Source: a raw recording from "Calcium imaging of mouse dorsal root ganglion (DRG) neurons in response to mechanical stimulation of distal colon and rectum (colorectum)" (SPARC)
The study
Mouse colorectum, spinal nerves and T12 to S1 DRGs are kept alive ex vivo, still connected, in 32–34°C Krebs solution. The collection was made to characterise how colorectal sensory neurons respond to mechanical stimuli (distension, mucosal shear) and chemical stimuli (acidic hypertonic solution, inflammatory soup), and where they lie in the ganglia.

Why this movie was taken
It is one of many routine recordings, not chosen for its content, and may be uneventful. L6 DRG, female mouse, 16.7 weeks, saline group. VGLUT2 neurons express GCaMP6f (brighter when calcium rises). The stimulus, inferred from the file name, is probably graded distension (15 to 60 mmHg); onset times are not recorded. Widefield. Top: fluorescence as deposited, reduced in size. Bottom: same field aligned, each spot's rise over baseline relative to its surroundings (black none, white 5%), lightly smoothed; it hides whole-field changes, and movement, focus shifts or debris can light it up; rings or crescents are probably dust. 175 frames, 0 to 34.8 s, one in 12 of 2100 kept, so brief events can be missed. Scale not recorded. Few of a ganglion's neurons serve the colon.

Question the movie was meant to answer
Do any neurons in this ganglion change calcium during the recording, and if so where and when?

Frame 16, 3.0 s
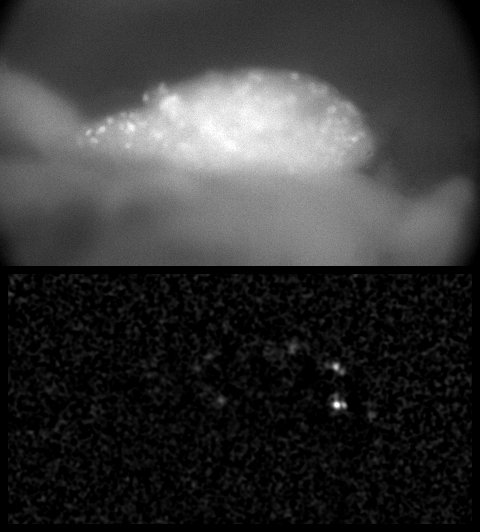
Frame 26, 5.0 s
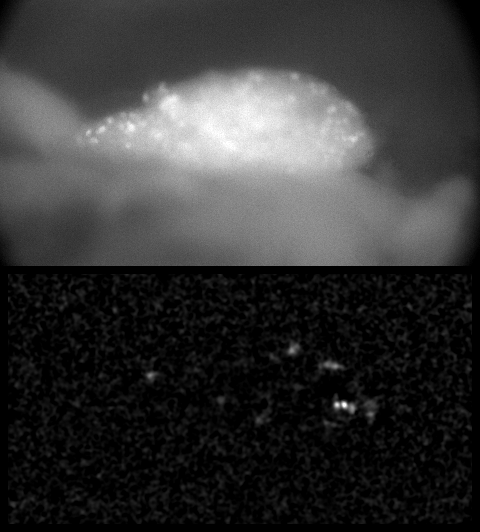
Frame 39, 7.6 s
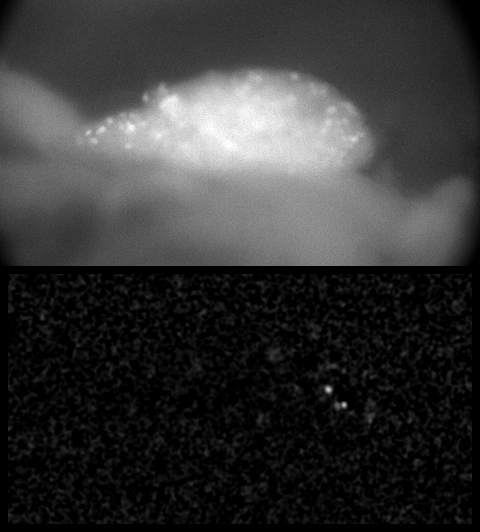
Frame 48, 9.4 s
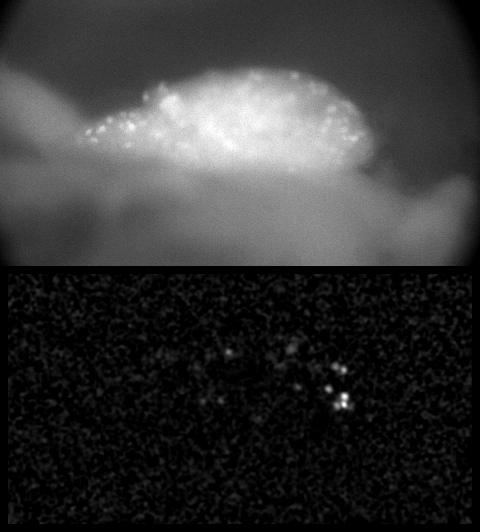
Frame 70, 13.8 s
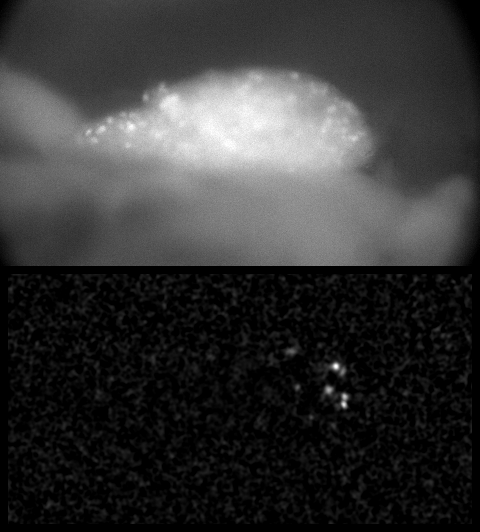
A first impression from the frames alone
Four small, regularly spaced shifts of the ganglion act as a built-in record of the unlogged stimulus. Seen: displacement begins at about 2.8, 9.1, 15.6 and 22.0 s, about 6.4 s apart, and each episode is held about 5 s and then relaxes. The shift grows over the first three steps, while the fourth is about as large as the third. Inference: the attached nerves transmit gut filling to the ganglion. The levelling at step 4 could mean a stiffening gut wall or nerves already taut, rather than equal pressures. This gives timing to a recording with no logged onset. It also warns that the nerve itself is pulled, so some firing could arise from axon stretch instead of colonic endings.

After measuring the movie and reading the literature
Ganglion movement marks four timed gut-filling steps
In three recordings of one mouse nerve ganglion, the tissue shifts very slightly four times for about five seconds each, matching the published gut-inflation schedule, so its movement can date the unlogged stimulus, but it does not show how strong each step was or that pulled nerves fire.

The decisive tests could not be run: there is no pressure trace, no unstimulated recording, and no slackened or tugged nerve. What is seen is the movement; its cause and route are inferred.

All four shifts are real. Registering the unaligned fluorescence gives steps at 2.8, 9.2, 15.6 and 22.0 s, each held 4.8-5.0 s, with plateaus of 0.37, 0.82, 1.23 and 1.21 pixels. The method recovers a known synthetic shift, and the ganglion moves 0.04 pixel or less before the stimulus. Keeping one frame in twelve limits timing to 0.2 s but would not create plateaus of five seconds.

Both other distension runs of this ganglion show four steps 6.4 s apart, starting about 1.4 s later. A T13 ganglion from another mouse has the same period but only three clear steps. In total 15 of 16 expected steps are clear, 12 in one ganglion. Neither of two mucosal shear runs shows a staircase, but both show one smaller, decaying shift. Movement alone therefore does not identify distension; its time course does. The published 5-s steps at 15, 30, 45 and 60 mmHg make distension the likely driver.

The mechanical story is weaker. Surrounding tissue moves too and the ganglion barely deforms in the image plane, as expected if the whole preparation is carried. Selective pull on the nerve is neither shown nor excluded. Levelling at step 4 occurs in two of three L6 runs; in lyr1_3 the shift rises from 1.12 to 1.54 pixels. The shift dates the steps but does not measure pressure.

Axon stretch as a cause of firing is untested, and the calcium evidence is mixed. Some spots in lyr1_3 respond fully at step 1 although the shift then grows 9.6-fold; others grow with the shift, as high-threshold endings or stretched axons might. Few bright spots chosen without regard to activity respond at three or more steps: 3 of 88, 8 of 100 and 4 of 100. An earlier paper says stimuli to axons away from their endings do not evoke firing, citing work not opened here.

The source paper already reports the motion, usually over 30 um and up to 50 um at 60 mmHg, and its Figure 3C caption describes a plot of it through a distension protocol. It treats the motion as an artefact. Reading it as a clock is a small practical addition. A weak lead remains: the coupling may change over three runs of one ganglion, if layer number is recording order.

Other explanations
(a) Stage, camera or focus jitter unrelated to the gut: about 2-5%. Against: period repeats in 4 of 4 distension movies and the shear time course differs. (b) Fluid, valve or chamber motion carrying the whole preparation: 40-50% as the route. For: flap and tissue move with the ganglion, and shear flow moves it too. (c) Selective pull through the nerve: 30-40%, untested. The nerve shift differs from the adjacent ganglion tip by up to about 0.3 px in both components in the main movie and lyr1_3, but this region is blurred and its null error reaches 0.16 px. (d) Step 4 levels because the wall stiffens or the nerve is taut: about 15%; 1 of 3 L6 runs does not level. (e) Axon stretch causes some firing: about 5-10%, untested. Evidence is mixed. Against: in lyr1_3, spots such as (104,313), 4.4, 4.4, 4.3, 3.4%, respond fully at step 1 although the shift grows 9.6-fold. For, or equally for high-threshold colonic endings: other spots grow with the shift, e.g. (95,276) 0.8, 1.8, 3.7, 7.1% in lyr1_3 and (130,344) 0.3, 2.7, 3.9, 5.5% in the main movie. A low-threshold axon response would also fit the flat spots.

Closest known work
PMC7991386 (opened, most of the text) is nearest: same laboratory and kind of preparation; reports and, by its caption, plots DRG translation during distension, as an artefact to remove, with larger shifts. Left over: use of the shift as a clock, and its run-to-run variation. PMC6513768 (opened in part): same step protocol; L6 among the DRGs; says translation must be no more than a few microns and that valve control was built to achieve it. PMC3791392 (opened in part): colon stretch activates afferent endings; its introduction says stimuli to axons away from transduction sites do not evoke firing, citing work I did not open; no pulled DRG. PMC7712199 (abstract opening only): colorectal mechanics; not a test of this.

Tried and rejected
First count of bright spots per step in the main movie: 3-6 rises and 3-8 falls, versus 5 and 2 in the pre-stimulus null, so no support. Repeated with on-off contrast: bright spots chosen without regard to activity that respond at 3 or more of 4 steps were 3 of 88 (main), 8 of 100 (lyr2_2) and 4 of 100 (lyr1_3), versus 0, 0 and 1 passing a half-period-shifted null with a looser rule of 2 of 3. Spots picked for activity gave 13, 20 and 14 of 40, versus 2, 2 and 5, but that choice is circular. Falls also occur (0-6 spots per step), so motion residue remains in some traces. Matching the shear shift to small distension steps cannot separate axons from endings, because shear also stimulates endings. Regional shifts of blurred tissue were not treated as strain. Searches for ganglion motion as a timing signal or axon stretch in this preparation found no direct match; absence from these searches is not proof.

